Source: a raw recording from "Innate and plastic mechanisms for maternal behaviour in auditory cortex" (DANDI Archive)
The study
Mouse pups away from the nest emit ultrasonic distress calls, and virgin females can learn to retrieve them while co-housed with a mother and litter. The authors imaged auditory cortex of female mice during tones, pup calls and calls morphed in tempo, to ask how much call sensitivity is innate and how pup experience and oxytocin shape it.

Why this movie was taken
This pup-naive virgin was never co-housed; she is a control for hearing calls under the microscope on three consecutive days. Calls with changed inter-syllable intervals were played (the session name includes 61f, listed as a prototypical call), but sound times are not stored. In vivo two-photon imaging of a calcium indicator (type not recorded) in excitatory neurons; cells brighten as calcium rises with firing. One grey panel, 3.9 frames/s, 58.11 s excerpt (raw frames 468-701 of 820). A 7-frame (1.8 s) running mean and 1.3 px smoothing blur brief or small events; fine flicker is photon noise. Fixed contrast, no motion or bleaching correction, enlarged 1.5-fold; scale not recorded; the view may be rotated or mirrored.

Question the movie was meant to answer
Do excitatory neurons in a naive female's auditory cortex change in brightness during tempo-morphed pup calls, and which ones? The clip may be uneventful.

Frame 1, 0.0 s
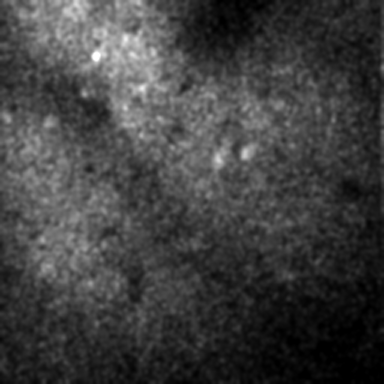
Excitatory neurons in this naive female's auditory cortex sit within a dense mesh of dendrites and axons, the neuropil, and both carry the calcium indicator. Sound reaches them through the auditory thalamus and local recurrent connections. When a neuron spikes, voltage-gated channels admit calcium, the indicator brightens, and the signal decays over roughly a second as calcium is cleared. Inhibitory neurons shape these responses but are unlabelled here. Pup calls are rhythmic syllable trains, so changing the inter-syllable interval tests which tempos drive these cells before any maternal experience.

At the start most of the network looks quiet, or at least too weakly active to stand out: the neuropil gives a diffuse, uneven glow and few cell bodies rise above it. Two neighbouring compact cells near the middle of the tissue are brighter than their surroundings, and a few fainter ones lie beside the dark diagonal band. That band and the other dark areas are probably shadows of blood vessels, which block the light, so dimness there need not mean silence. The smallest, most intense spot could be a process, an indicator-filled cell or autofluorescent debris. One frame cannot separate firing from high resting calcium or strong expression; a rise and decay would.

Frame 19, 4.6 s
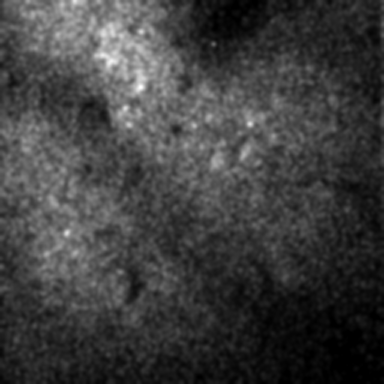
A few small structures are active on their own schedules, while the two central neurons stay near a steady resting glow. The most intense spot, in the dense neuropil, loses its brightness over about 3 s with a smooth, slowing decay, as calcium does when it is pumped and buffered away after firing. A faint soma-sized cell across the dark band is brightest near 1 s and back at background by about 2 s. A small spot above the central pair emerges late, and a spot beside the edge of the dark band stands out slightly from about 2.3 s. The central pair dims a little after the first second.

The tissue seems to hold still. The dark gaps, probably vessels or unlabelled cells, seem to sharpen and blur, but no more than photon noise alone would make them, and the fine texture of the neuropil keeps its pattern. That favours calcium clearance over cells slipping out of the plane, although the spot's small size suggests a process or a partly sectioned cell. The neuropil glow also dips by about 4% towards 2.6 s and partly recovers, a small shared change that could be calcium in many fine processes, blood flow or illumination.

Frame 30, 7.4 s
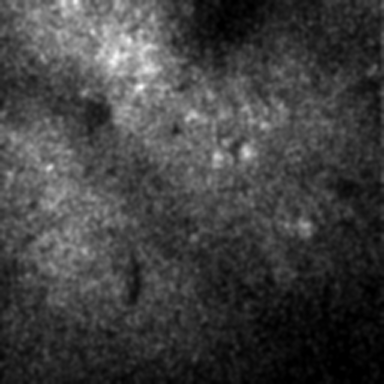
One excitatory neuron probably fires here: a compact, soma-sized cell well away from the central pair, on the side opposite the dark band, emerges at about 5.1 s, is brightest from roughly 6.1 to 6.9 s, and is fading by 7.4 s. A short burst of spikes would do this, with calcium entering quickly and then being cleared; the running mean stretches the apparent rise. Its immediate surroundings change little while it brightens, and the tissue texture stays in place, so movement in depth is a weaker explanation.

The right-hand cell of the central pair brightens modestly towards the end, and the small spot above the pair fades early. The neuropil is not quite flat: it dips near 5.9 s and then gains about 3% over several regions by 7.2 s. That small swell could be calcium in many fine axons and dendrites, though blood flow or illumination could contribute. Strong somatic activity remains sparse, and without sound times neither the cell nor the swell can be tied to a call.

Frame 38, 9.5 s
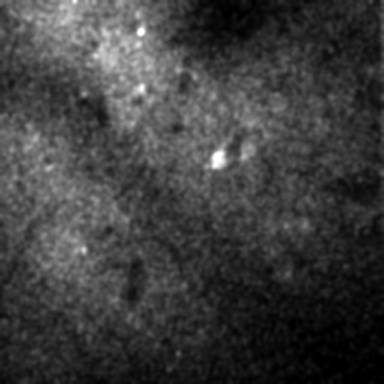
The left cell of the central pair becomes the brightest neuron so far: it starts to brighten at about 8.4 s and climbs steeply to 9.2-9.5 s, while its right-hand neighbour falls back to its usual level. A burst of spikes loading its cytoplasm with calcium is the likely cause. Two adjacent excitatory neurons need not share the same inputs: in mouse auditory cortex, frequency preference varies among neighbouring cells (PMC7269667).

It is not alone. A spot in the dense neuropil brightens from about 7.4 to 8.2 s, and small points at the dark band, across the band and above the central pair peak near 8.2 s, close to the crest of a small neuropil swell. The neuropil then dims by about 4% by 9.5 s. This loose clustering suggests several cells and processes receiving a shared drive, but not all at the same instant. The dark gap between the central cells keeps its contrast within noise, so I do not read the brightening as a cell rising into view.

The cell that brightened near 6.5 s fades to two faint points by about 8.2 s, as expected when calcium clears. Whether a call or the network's own activity drove these events cannot be told.

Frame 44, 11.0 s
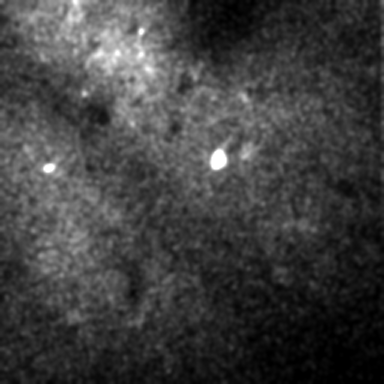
The left cell of the central pair stays brightly lit rather than recovering, filling out to a solid oval by about 10.2 s and holding there. A thin process, probably a dendrite, becomes visible running from it past the neighbouring dark gap. Sustained spiking would load soma and dendrite together, and the surrounding gap and neuropil texture stay in place, so continued activity is the better explanation. The display is saturated here, so the plateau may hide further rise or early decay.

Across the dark band, a small oval body brightens from a faint spot at 9.5 s to a steady, intense one by about 10.5 s. It occupies the same place as a spot that had flashed near 8.2 s, so this is a second rise at one site within about 3 s. It is only about two thirds as wide as the left cell, so it may be a partly sectioned soma or a thick process.

Two separated structures are therefore active together, each with its own onset. They could share an input or simply overlap by chance. The right neighbour remains at its usual weak level.

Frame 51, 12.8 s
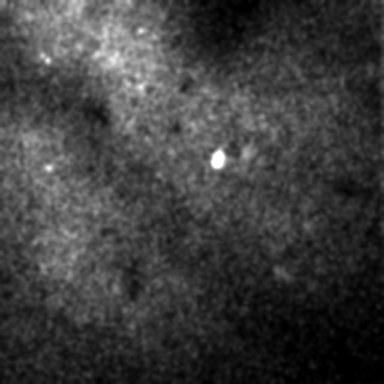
The left cell of the central pair stays saturated, now for more than 3 s, although its body looks slightly narrower and the thin process leaving it has faded by about 12.3 s. Continued spiking or a high calcium load would maintain the soma. A thin dendrite has little volume for its surface and probably clears calcium sooner, or simply drops below the noise first.

The small oval across the dark band shrinks and dims steadily from about 11.5 s, a pace that suits calcium clearance. As it fades, a small spot at the dark band's edge and points in the dense neuropil also weaken, while a pair of new points rises farther along the band to a first peak near 12.5 s. Because the vessel gaps and neuropil texture keep their pattern, I read this as a turnover of active fine processes, some perhaps belonging to the same neurons, rather than an exchange of planes. The right neighbour stays weak, and the neuropil glow dips by about 2%, so the activity stays local.

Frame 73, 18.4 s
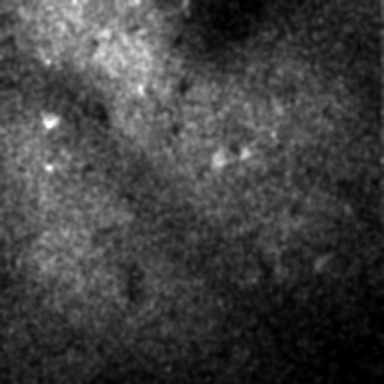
The left cell of the central pair sheds its calcium load after a long burst of activity. It stays saturated until about 14 s, falls to a modest glow by about 17 s, and then levels off with its body still in place beside an unchanged dark gap. A decline over several seconds suggests that spiking tapered off rather than stopped at once, though a slow indicator and the running mean also stretch it.

Other structures take their turn. An intense spot in the dense neuropil rises after about 14 s, peaks near 15.6 s and decays, at the same place as the bright spot of the opening seconds. Across the dark band, a soma-sized cell shows faintly at 17.4 s and is bright by 18.4 s, where a fainter cell had glowed in the first second and a half; a second burst in the same neuron is the simplest reading. The small oval near it brightens again as well, by about 17.9 s.

The neuropil reaches a low near 16.6 s and then swells by about 5%, peaking as these two bodies brighten. A modest shared drive may therefore accompany this activity, although it is far weaker than the somatic signals.

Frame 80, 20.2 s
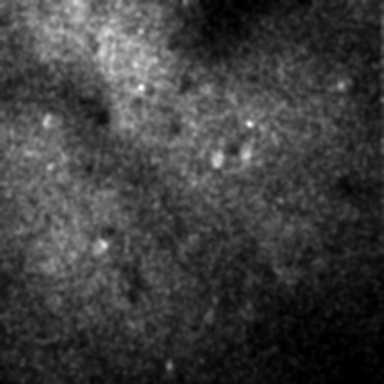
Activity passes from one set of neurons to another. The soma-sized cell across the dark band holds until about 18.7 s, then dims steadily to a pale crescent by 20.2 s, and the small oval beside it fades in parallel. Both declines suit calcium clearance after firing, since each is smooth and stays in place.

As these fade, others brighten within about a second: a sharp spot above the central pair, where small spots had already come and gone, a faint body far to its side, and, from about 19.2 s, a compact, soma-sized neuron across the band beside a dark hole. That last cell climbs rapidly and is near its peak at 20.2 s. The hole does not open with it; dark gaps look crisper next to a bright cell and otherwise vary no more than photon noise.

The left cell of the central pair keeps its modest glow, and the right one changes little. Meanwhile the neuropil falls by about 3% from the small swell at 18.4 s, so these onsets do not ride on a widespread surge.

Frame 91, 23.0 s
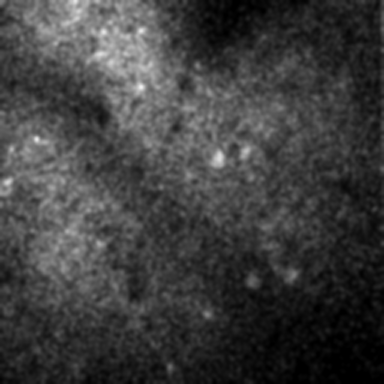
Several neurons complete brief bursts while others begin, and there is no sign that the tissue has changed plane. The compact neuron across the dark band holds until about 20.7 s, then fades into the neuropil by 22.0 s. The small oval, the spot above the central pair and the far-side body dim over a similar period. Each keeps its position, as expected when calcium is cleared after overlapping bursts.

Beyond the central pair, a roughly triangular body appears from 20.7 s and brightens to a soma-like shape by 22.0 s, with a second, rounder one beside it by 23.0 s. In so dim a region an outline sharpens simply because a brightening cell rises out of the noise, so firing is a good explanation for both. A body at the field's edge, across the dark band, begins to brighten by the end, together with a small point nearby.

The left central cell dips near 21.5 s and recovers by 23.0 s, probably a small increase in its firing; the right one changes little. The neuropil stays within about 2%, so the activity is staggered across single cells, and none of it can be linked to a call.

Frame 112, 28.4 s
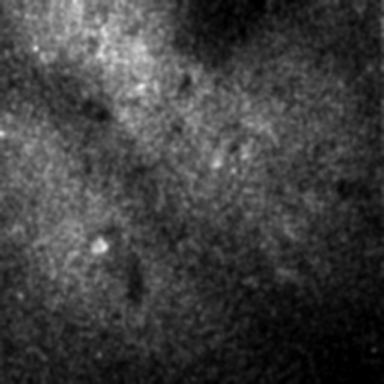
One excitatory neuron across the dark band begins a strong burst at the end of this interval. A compact, soma-sized body brightens sharply between about 27.2 and 28.4 s. It lies at the same place, beside the same dark hole, as the neuron that fired near 20 s, and it had glowed weakly again around 24 s. Rapid calcium entry into a cell already in the plane is the natural explanation, and repeated activity at one site makes a chance reveal by movement unlikely.

Before this, other bursts run their course. The body at the field's edge peaks near 24.1 s and fades by about 26 s, and the intense spot in the dense neuropil returns near 24.6 s in its old place and then decays. Of the two soma-like bodies beyond the central pair, the rounder fades by about 25.6 s and the other flattens to a faint streak as its signal sinks towards the noise.

Both central cells weaken slightly. The neuropil swells by about 2% near 23.8 s, close to the edge body's peak, dips by 25.9 s and recovers, so any shared drive is small.

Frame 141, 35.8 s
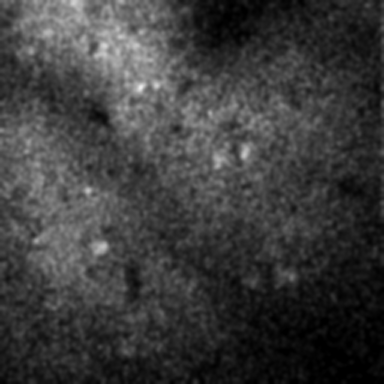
The neuron across the dark band completes a full rise and decay, one of the clearest cases of firing so far. Its compact soma brightens further to saturation by 31.0 s, stays there until about 33 s, then dims to a modest glow by 35.8 s without leaving its place. Several seconds of spiking, followed by calcium clearance as firing tapers, would produce this; the running mean softens the timing and saturation hides the peak. The nearby dark slit looks paler or darker from moment to moment, but no more than photon noise would make it, so a depth shift is not needed.

Smaller structures are active around the same time. A spot in the dark band is bright near 29.7 s and the intense spot in the dense neuropil is bright again near 31.2 s, both in places where they had brightened before. From about 33 s the two soma-like bodies beyond the central pair light up together again, as they had near 22-23 s, which suggests that they share input or were each driven by the same network event.

The central pair stays near its resting glow. The neuropil varies by only about 2-3%, so this long burst belongs to one cell, with no known link to a call.

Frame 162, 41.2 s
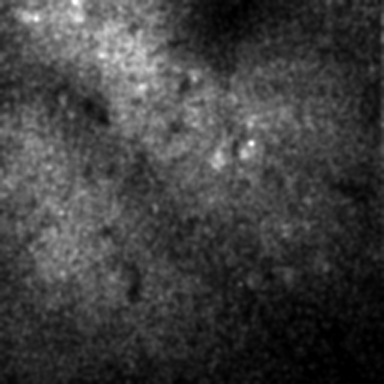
The neuron across the dark band finishes its burst and clears its calcium slowly. Its soma dims from a modest glow to a weak one by about 38 s and reaches the level of the surrounding neuropil by about 41 s. The decline is smooth and the nearby slit and hole stay within noise, so it looks like quiescence rather than a cell leaving the plane. A tail this long suggests a heavy calcium load, residual spiking or a slow indicator.

Both central cells are near their dimmest at 38-39 s. A sharp point at the right cell's edge rises from about 39.7 s to 41.2 s; it is smaller than a soma, so it is probably a process, perhaps a dendrite or an axon, becoming active. In the dense neuropil a spot rises near 38 s and others follow by the end. The left cell begins to brighten at about 41 s.

The neuropil sinks to its lowest level so far, near 37.1 s, then recovers by about 4-5% by the end. The local network thus seems to pass through a quiet spell and become more active again, although blood flow or illumination could also lower the diffuse glow.

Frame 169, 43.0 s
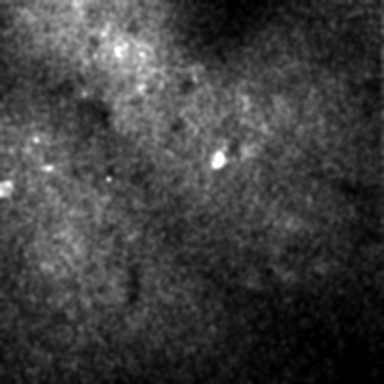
Several neurons and processes brighten together, the most coordinated event so far. The left central cell climbs from about 41 s to saturation by 42.5 s. Across the dark band, a soma-like body at the edge of the field and a small intense oval rise from about 41.5 s, with a small point nearby, and a body in the dense neuropil joins them by 42.5 s. Most of these sites had been active before, each keeping its place. Common input to a scattered group of excitatory cells would explain this. It could be a sound response or a spontaneous network event, and the missing sound times prevent a choice.

The neuropil swells by about 3% near 42.0 s, as expected if many fine axons and dendrites are also active, and falls back by 43.0 s. The vessel gaps and the tissue texture keep their pattern, so an abrupt depth shift is not supported.

Two things do not join in. The right neighbour of the left cell stays weak, so the event is selective even between adjacent cells. One sharp point beside the band is a single-frame flash, stretched by the running mean into a flat 1.8 s plateau, and is not a neuron.

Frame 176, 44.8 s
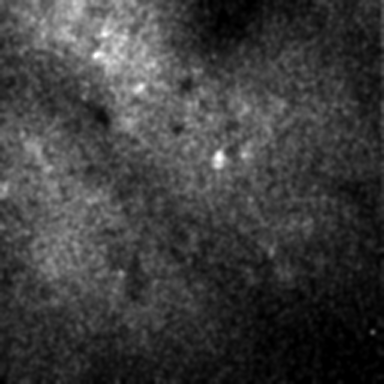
The group of neurons that brightened together now clears its calcium. Across the dark band, the soma-like body at the field's edge, the small oval and the point above it all fade between 43.3 and 44.8 s. The body in the dense neuropil dims as well, and the left central cell drops from saturation to a narrower, still bright oval. The decays are smooth and the bodies stay where they were, while the neuropil keeps its texture. An event that ends in several cells at once suggests that their shared drive has ceased.

The left cell falls more slowly than the small oval or the edge body, perhaps because it fired longer or holds a larger calcium load. Its right-hand neighbour shows no matching transient.

One structure goes the other way: the intense spot in the dense neuropil, active several times before at this place, brightens again near 44 s as the others decline. It therefore follows its own timing. The neuropil glow sinks by about 2% to a low near 43.8 s, so activity is falling overall, and the end of the event gives no hint of its cause.

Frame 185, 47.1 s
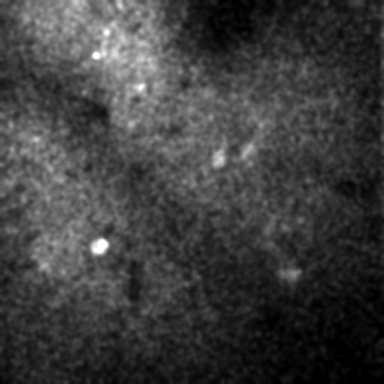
The excitatory neuron across the dark band fires again. Its soma is at background at 45.6 s, plain by 46.1 s and saturated by 47.1 s, with one side bright first and the rest filling in. It lies at the same place, with the same hole beside it, as the burst at 28-35 s, so this is almost certainly the same cell. Its rise takes about a second even after the running mean's stretching, much steeper than that earlier burst, which suggests a more abrupt onset of spiking.

Other sites join within the same two seconds. The triangular body beyond the central pair brightens from about 46 s, as it had near 22 s and 34 s, and the intense spot in the dense neuropil climbs again. Points across the band, including the small oval, begin to rise. The left central cell meanwhile keeps dimming after its own burst, so the newly active group differs from the one that brightened near 42 s.

The tissue texture does not change beyond noise, and the neuropil gains only about 1-2%. Sparse firing in several recurring cells fits better than movement, with no known link to a call.

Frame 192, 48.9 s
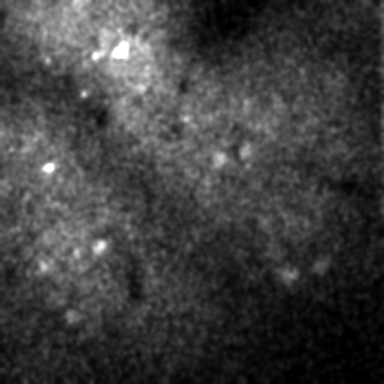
The wave of activity that began near 46 s spreads to more neurons. In the dense neuropil a large, roughly triangular body, soma-sized and shaped like a pyramidal cell, goes from a faint patch at 47.3 s to saturation by 48.1 s and stays there. A burst of spikes could load it that fast, and the same place had brightened more weakly near 43 s. Its intense neighbouring spot peaks at about the same time.

Across the dark band, the small oval strengthens from 47.6 s to saturation by 48.9 s, a point at the band's edge rises, and the far-side triangular body gains a faint partner. About half of the sites that flash repeatedly in this field have now brightened since 46 s, a broader recruitment than near 42 s. A shared input, a sound or spontaneous network activity could each recruit them.

The neuron that was saturated at 47.1 s dims in place, as expected when its spiking slackens and calcium is cleared. The central pair stays modest. The neuropil rises by only about 1%, so the recruitment is of particular cells rather than of the whole tissue.

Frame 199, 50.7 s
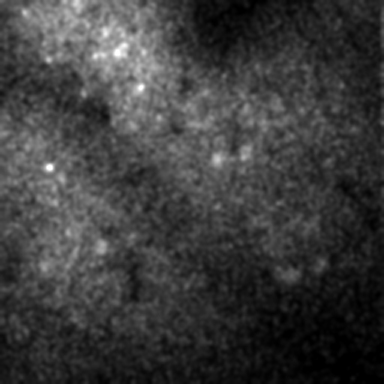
The recruited neurons begin to fall silent together. The triangular body in the dense neuropil stays saturated until about 49.7 s, then shrinks and dims, and by 50.7 s only two or three of its brightest parts stand above the neuropil. A soma losing calcium would shrink under a fixed display range in this way, although a few overlapping processes could also lie at this site. Its neighbouring spot fades over the same second.

Across the band, the previously saturated neuron dims further, and the small oval starts to weaken while remaining bright. The spot at the band's edge fades, but a point farther along the band rises to a peak near 50.2 s, later than the rest. Both central cells and the far-side pair change only slightly.

The neuropil glow falls by about 3-4% by 50.4 s, so the quieter spell extends to the fine processes, or to the tissue's blood flow. The vessel gaps and neuropil texture keep their pattern. Cells dimming at different rates from fixed places is what uneven firing and clearance would give, and it does not require the plane to leave them.

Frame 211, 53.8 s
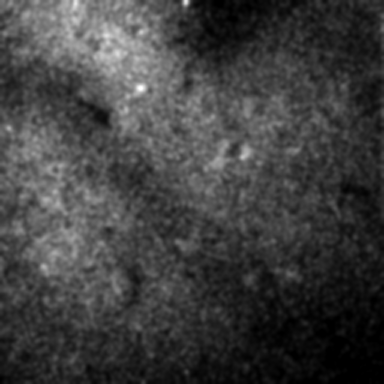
The bright neurons finish clearing their calcium, and then the neuropil swells with no strong burst in any one cell. Across the dark band, the small intense oval fades steadily until it is lost by about 53.2 s, looking stretched only as its signal nears the noise. The remains of the triangular body sink into the neuropil over the same period, while the spot beside the edge of the dark band persists. The neuron that burst at 46-47 s reaches nearly its resting level by about 52.2 s, with its hole and the nearby slit still in view, so calcium clearance explains its fading well.

The left central cell returns to a pale resting shape, so the gap beside it looks clearer by contrast.

From a low near 51.7 s the neuropil then brightens by about 6% by 53.8 s, and it does so in the dense neuropil, around the central pair and across the band alike. This is among the clearest shared changes so far. It may report synaptic input and axonal activity that bring few cells here to strong firing, but blood flow or a change in illumination could add to it, and its cause is unknown.

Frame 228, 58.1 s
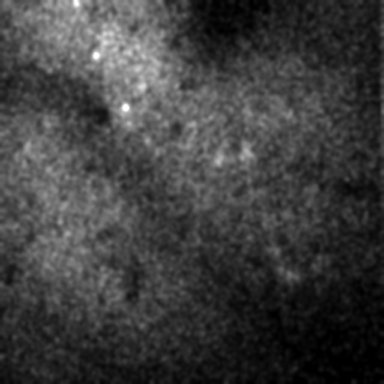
Activity is mostly low again, then a few small structures switch on at the end. The neuropil swell subsides, losing about 5% by 56.1 s, and recovers by about 4% by 58.1 s. As it recovers, a point at the band's edge goes from faint at 56.6 s to intense by 57.3 s, and the intense spot in the dense neuropil brightens over the same second at the place it has used since the first frame. Both hold to the end. They are too small for ordinary somata, so they are probably processes or thin slices of cells loading with calcium.

The persistent spot beside the edge of the dark band weakens slightly, and the dark holes near it look clearer in some frames, within what noise would do. The far-side triangular body brightens modestly once more. The central pair stays near rest, and the neuron across the band that fired at 28-35 s and 46-50 s is silent.

The tissue texture still matches the earlier frames, so a new depth shift is not needed. Firing is well supported for several cells, but without sound times none can be called call-responsive.

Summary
Excitatory neurons in auditory cortex receive sound through the thalamus and local recurrent connections. Spiking admits calcium, the indicator brightens, and the signal falls as calcium is cleared. Here a scattered set of neurons and processes flashed at fixed places, typically rising in about a second and decaying over one to five. The left central cell brightened from 8.4 s, stayed saturated to about 14 s and faded by 17 s; it rose again at 41-42.5 s and declined slowly. A neuron across the dark band fired near 20 s, strongly from about 27.2 s (saturated 31-33 s, cleared by about 41 s), and again from 46 s. Many other sites also recurred. Onsets bunched in time more than chance would predict, most clearly near 42 s and 46-49 s, when about a third and then half of the active sites brightened. The neuropil rose and fell by about 2-7%, partly together across regions. I found no sign of a depth shift: vessel gaps varied no more than photon noise and the tissue texture held throughout, with sideways movement of a small fraction of a cell width. A depth change too small to alter that texture cannot be excluded.

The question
The movie answers it partly. Some excitatory neurons do change brightness: the left central cell, the recurring neuron across the band, the soma-sized cell that fired near 1 s and 18 s, the cell at 6-7 s, the triangular body in the dense neuropil at 47-50 s, the body at the field's edge near 24 and 43 s, and the far-side pair near 22, 34 and 48 s. The right central cell hardly changes. Whether any change was caused by a call, or by its tempo, is not answered, because sound times are missing; the bunched onsets could be sound responses or spontaneous events. Such sparseness is expected: in awake rat auditory cortex a sound typically drives fewer than 5% of neurons strongly at any instant (PMC2214813). Brief or weak responses could be hidden by smoothing.

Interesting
First, the neuron across the band fired at least three times at one site, twice for several seconds. The left central cell behaves similarly, and in another recording from the same mouse and day it stayed saturated for about 12 s. Prolonged bursts could be spontaneous or driven. I am fairly confident that each site is one cell, and less so about the cause; sound timestamps would test it.

Second, the left central cell saturated while its close neighbour stayed weak, both at 12.8 and at 42.5 s. Neighbours may differ in inputs or tuning, as local variation in frequency preference in mouse auditory cortex suggests (PMC7269667), or in indicator expression. Confidence is moderate; many repeated calls and tones would separate these.

Third, groups of sites brightened together near 42 s and 46-49 s, and the neuropil swelled by about 6% at 52-54 s with little strong somatic firing. Shared input, arousal or calls could each do this. Blood flow can also alter two-photon signals, by amounts comparable to population-averaged activity (PMC12119086), so the small neuropil swells are less certain than the cellular bursts. Sound times, with a calcium-insensitive marker, would decide.

